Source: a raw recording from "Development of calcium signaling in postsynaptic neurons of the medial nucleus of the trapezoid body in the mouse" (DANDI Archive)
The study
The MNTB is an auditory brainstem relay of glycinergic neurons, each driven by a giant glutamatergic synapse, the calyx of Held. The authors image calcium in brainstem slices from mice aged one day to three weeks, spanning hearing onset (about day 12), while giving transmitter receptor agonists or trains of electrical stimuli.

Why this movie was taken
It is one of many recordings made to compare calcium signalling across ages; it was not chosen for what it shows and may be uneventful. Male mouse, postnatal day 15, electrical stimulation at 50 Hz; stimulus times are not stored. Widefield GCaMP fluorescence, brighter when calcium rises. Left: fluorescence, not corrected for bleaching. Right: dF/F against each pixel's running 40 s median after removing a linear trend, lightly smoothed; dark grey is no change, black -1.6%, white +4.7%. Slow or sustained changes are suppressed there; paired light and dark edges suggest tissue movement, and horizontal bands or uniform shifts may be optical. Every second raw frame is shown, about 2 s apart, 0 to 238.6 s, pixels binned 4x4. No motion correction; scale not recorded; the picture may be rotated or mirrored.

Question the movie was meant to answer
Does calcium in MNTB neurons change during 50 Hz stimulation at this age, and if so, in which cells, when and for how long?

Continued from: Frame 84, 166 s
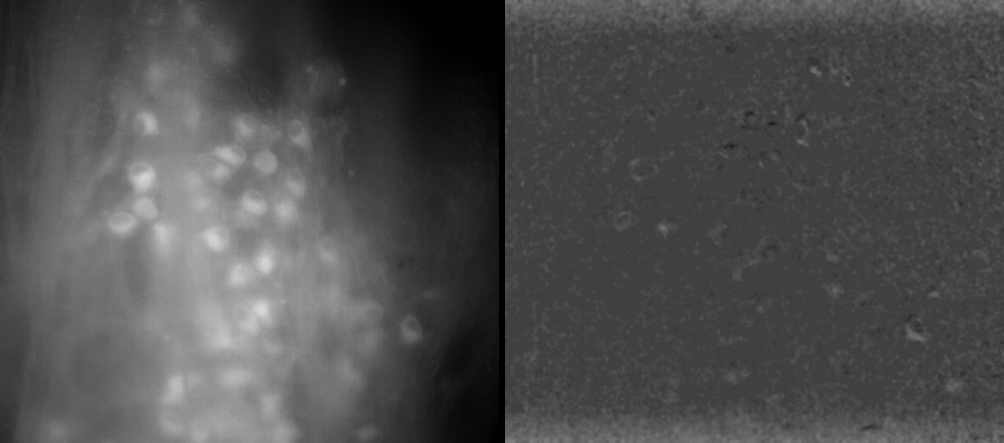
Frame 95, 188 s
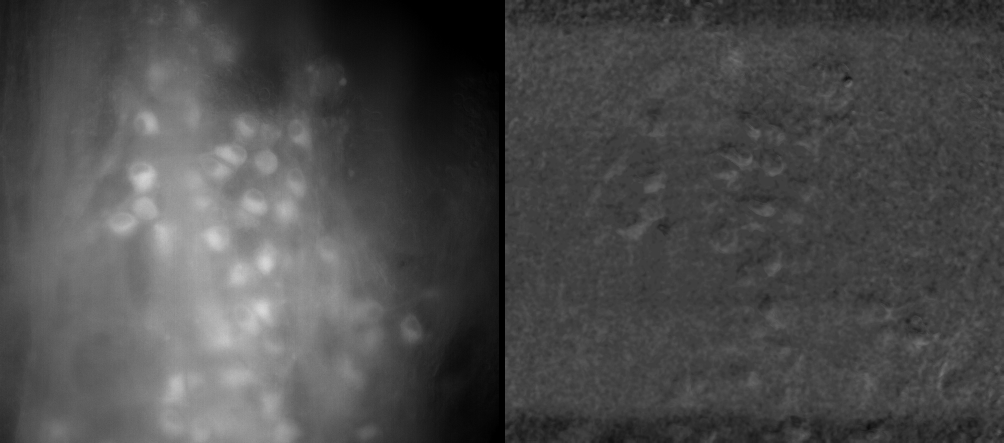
The principal neurons still show no calcium rise that fills a soma. The flank candidate from 166 s declines gradually through 172 s and is back level with its surroundings by about 176 s, when a dark mark takes its place; the mark is still there at 188 s. Calcium clearance could dim it over this time, but blurred somata elsewhere that brightened with it fade as well, and a lasting dark mark suits a change of focus or position better.

Between 170 and 174 s many somata gain dark crescents on one side and thinner light edges opposite. The bright speck splits into a dark and light pair in the same direction, so the slice has probably shifted. This contrast largely fades by 180 to 184 s.

By 188 s light caps and arcs appear on several central and flank somata, more conspicuous than their dark partners. A small calcium component is possible, but these signals stay on the side that was light at 174 s, and the speck and isolated neuron show paired edges again. In aligned frames the somata do not rise above their surroundings at 188 s, so another displacement is likelier. Nothing resembling the patches of 122 to 124 s appears here, including around 182 s.

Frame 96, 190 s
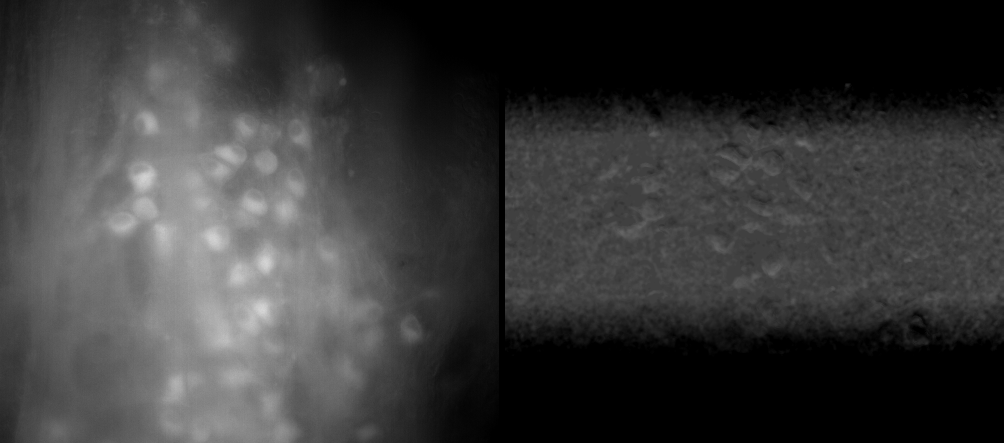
The principal neurons still show no calcium rise that fills a soma, and the light caps seen at 188 s have not grown into one. In the middle of the cluster, which stays readable, several caps have thinned or faded, including those on one flank soma and one central soma. Others persist as partial caps, while fine light and dark arcs sharpen where neighbouring somata meet. Calcium being cleared could dim the caps, but it would not draw new paired edges along cell borders, so a small change in position or focus remains the better explanation. The isolated neuron agrees, with alternating dark and light contours rather than an evenly brighter cytoplasm.

The tissue on both sides of this middle zone falls below the display limit within 2 s, together with empty background, while somata there look much the same in raw fluorescence. This is an optical drop, not calcium falling, and a modest response in those outer cells would be hidden.

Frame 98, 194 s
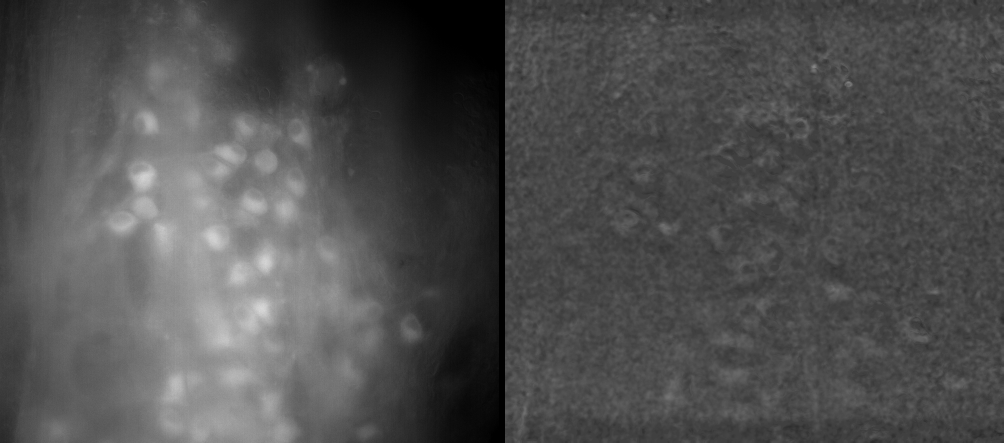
The principal neurons now give another weak, widespread candidate signal, though still not a clear calcium response. At 192 s the central somata carry only faint partial caps. By 194 s, many cells across the cluster are slightly lighter than the neuropil around them: sharply focused somata show rings or arcs, while blurred, deeper-looking somata toward one end show broad patches with little matching darkness. A small calcium rise in the cytoplasm around the nucleus could look like this, and it is less one-sided than the caps at 188 s.

However, the slice moves by about 2% of a soma diameter between 192 and 194 s, and the bright specks beyond the cluster, the isolated neuron's border and a thin fibre near it lighten too. In aligned frames most sharply focused somata no longer stand out, and one flank soma and a few blurred ones gain only 0.3 to 0.4%. Movement with a slight refocus is therefore likelier than firing, although the blurred cells leave some doubt.

The outer tissue and empty background recover together between 192 and 194 s, so that is optical, not neuropil firing. Any onset in the outer somata before 194 s was hidden in dF/F.

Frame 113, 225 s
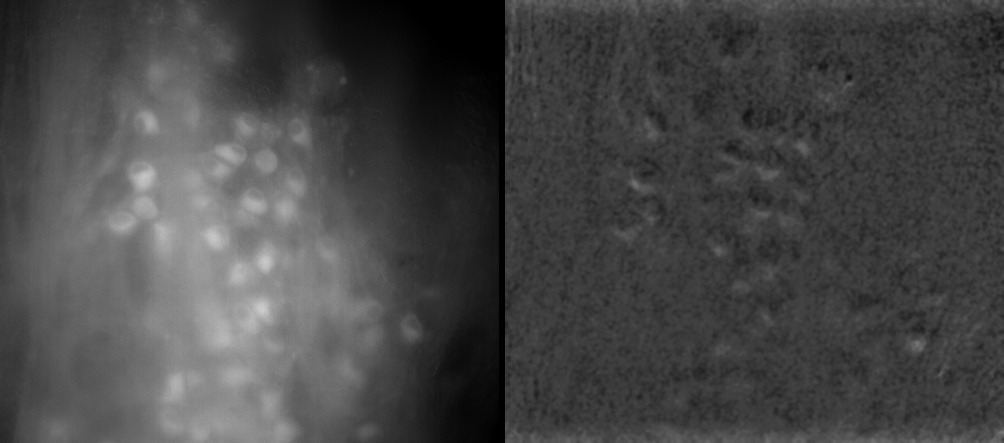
The principal neurons still show no calcium rise that fills a soma, and the widespread candidate at 194 s did not hold. By 201 s the faint rings and patches have given way to strong light edges on one side of most somata, with dark crescents opposite. This pattern weakens through 205 s and leaves only thin outlines by 209 s. At 215 s a weaker pattern appears with the sides swapped; it almost disappears at 221 s, then returns clearly by 225 s, while raw somatic fluorescence barely changes.

Calcium loading and clearance could brighten and dim the cytoplasm, but would not swap sides across many cells together, so the slice probably moved one way and then back past its median position. The isolated neuron goes from a ring to a compact light patch beneath a dark edge, and the specks beyond the cluster turn from light to dark, supporting this. Its patch alone could pass for a response, but its dark partner argues against that. A small transient during these shifts remains possible.

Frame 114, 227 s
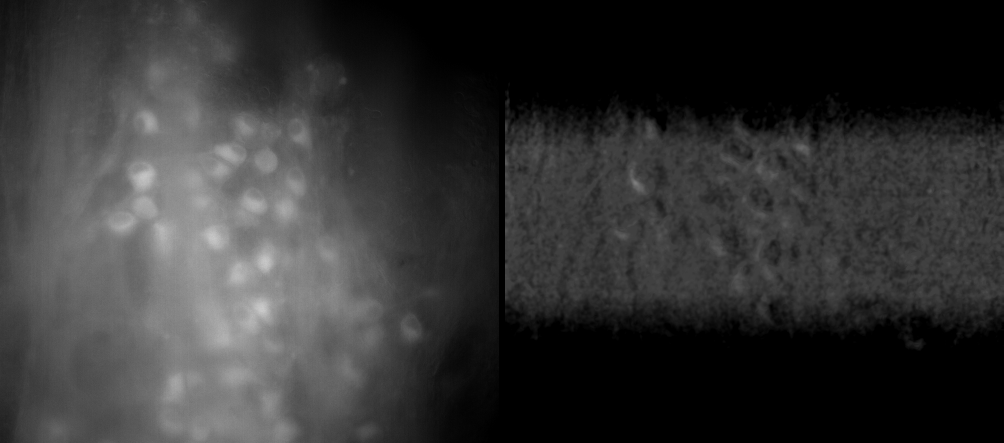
The principal neurons still show no calcium rise that fills a soma. In the middle of the cluster, which stays readable, the light patches of 225 s have thinned or faded. Several central somata now have dark oval interiors bordered by fine light arcs, and the paired edges have turned to a different direction. Calcium clearance could dim the patches, but it would not redraw the edges at a new angle, so the slice has probably shifted again or changed focus. One flank soma keeps a sharp light sliver, now drawn out along its border rather than spread through its cytoplasm.

The isolated neuron remains lighter than its surroundings, so its patch has outlasted one frame. However, it now looks like an irregular partial outline, and any dark partner is hidden below the display limit, so it is still only a weak candidate.

The steep fall on both sides of the middle zone includes empty background, making it optical; a modest response in the outer somata would be missed.

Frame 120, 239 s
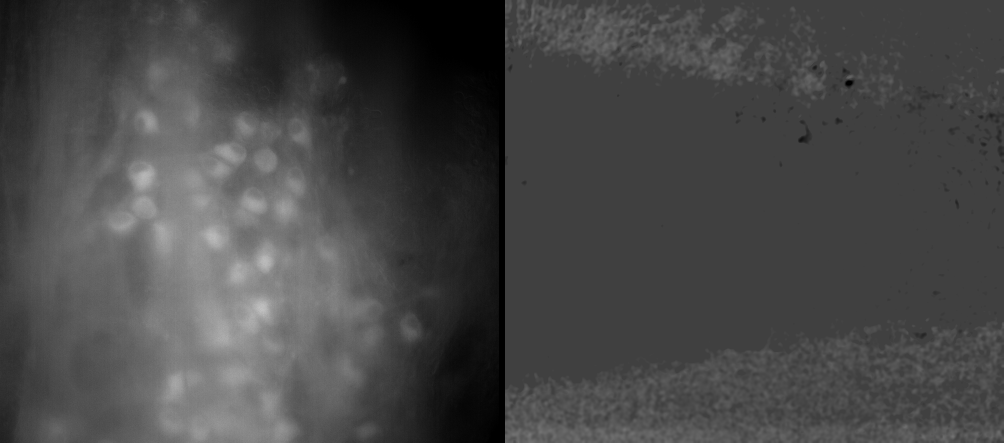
The principal neurons end the recording without a recognisable calcium response, although much of this last stretch is unreadable in dF/F. From 229 to 233 s nearly the whole field, including empty background, drops below the display limit while the somata keep their raw appearance. The drop of nearly 5% from 225 to 231 s has the same spatial pattern as the swing around 128 s, so it is optical rather than calcium being cleared. As the field falls, one flank soma is 0.9% brighter relative to its surroundings for a single frame, at 229 s, and others by 0.3 to 0.45%. A brief response could do this, but the coincidence with the optical fall makes it unsafe to call one.

At 237 s many central somata emerge lighter than the tissue around them. A small calcium load is possible, but these are partial caps and wedges, and the isolated neuron shows a dark outline at 235 s that fades by 237 s, so displacement or refocusing is likelier. At 239 s most of the field is exactly zero, because there the last frame serves as its own baseline, so it cannot be judged.

Across the movie, no sharply focused soma shows a clear cytoplasm-wide rise and decay. The only local event clearly stronger than the drifting background is the set of diffuse patches at 122 to 124 s. At P15, brief spikes and fast clearance could keep calcium loads small, but optical swings, 2 s sampling and unknown stimulus times mean a somatic response cannot be excluded.

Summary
Each MNTB principal neuron is normally driven by one calyx of Held. Its glutamate triggers spikes, and calcium entering through glutamate receptors and voltage-gated channels [PMC3289649] should brighten GCaMP through the cytoplasm until buffers, pumps and exchangers clear it. At P15, other work shows brief spikes, which limit calcium entry per spike.

Here, no sharply focused soma showed a clear cytoplasm-wide rise and decay. The light and dark rims that came and went come from movement: the slice drifted by about half a soma diameter over the recording, mostly in one direction, fastest at 20 to 30 s, 68 to 82 s and 126 to 136 s. When the frames are aligned on the cells, the rims and most candidates, including 94 to 96 s and 188 s, largely vanish. Weak local rises of 0.3 to 0.6% remain in one flank soma and some blurred somata at 164 to 172 s and 194 to 196 s, both following shifts, so refocusing is likely.

One event stands apart. At 122 to 124 s, three diffuse patches gained roughly 0.6 to 1%, while the slice was nearly still, and had mostly gone by 126 s. The gradual dimming is probably mostly bleaching, though a slow calcium decline cannot be excluded. Field-wide swings around 104 to 136 s and from 227 s repeat one spatial pattern in both directions, and banded swings hid outer cells at 70 to 72, 86 and 190 s; both are probably optical.

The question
The movie answers this only partly. In the sharply focused somata it shows no calcium change longer than a frame or two above about 0.5% relative to their surroundings, apart from the slow, doubtful rise in one flank soma, so I cannot name a responding principal neuron. A rise shared by somata and the tissue around them would escape this comparison. The best candidate response is the set of patches at 122 to 124 s: beyond one end of the main cluster, between upper central somata, and beyond the other end, starting between 120 and 122 s and lasting about 4 s. In P7 slices of this dataset the field brightens at about 122 and 182 s, so a train just before 122 s is plausible; nothing similar appears here at 182 s. An optical ghost or passing particle remains possible: in a P21 recording a diffuse patch at a similar time changed place between frames, although the patches here stayed put. In the P7 slices, responses brightened nearly the whole field, so a diffuse response hidden in the optical swing is also possible, as is a brief response between frames or a failed stimulus.

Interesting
1. Most sharp somata are rings or crescents, but at least one central soma is almost evenly filled throughout. It could have GCaMP in its nucleus: in neonatal cortical slices, such filled neurons were linked to injury and did not join evoked activity [PMC11232372]. Focus may also miss the nucleus. I am confident of the difference, not its cause. A z-stack with nuclear and viability dyes would test it.

2. One ring-shaped neuron lies apart from the cluster. It might be an outlying principal neuron or another type with different inputs and calcium handling. Its isolation in this plane is clear; its identity is a guess. Glycinergic and calyx markers, with patch recording, could identify it.

3. The patches at 122 to 124 s are blurred, the best isolated about 1.4 soma diameters wide, while most sharp somata stay flat. They might be deeper somata, dendrites or neuropil driven by surviving axons. I am confident that they are not slice displacement, but not that they are calcium. Faster confocal or two-photon imaging with logged stimuli, repeated trains, a calcium-insensitive reference and receptor blockers would decide.

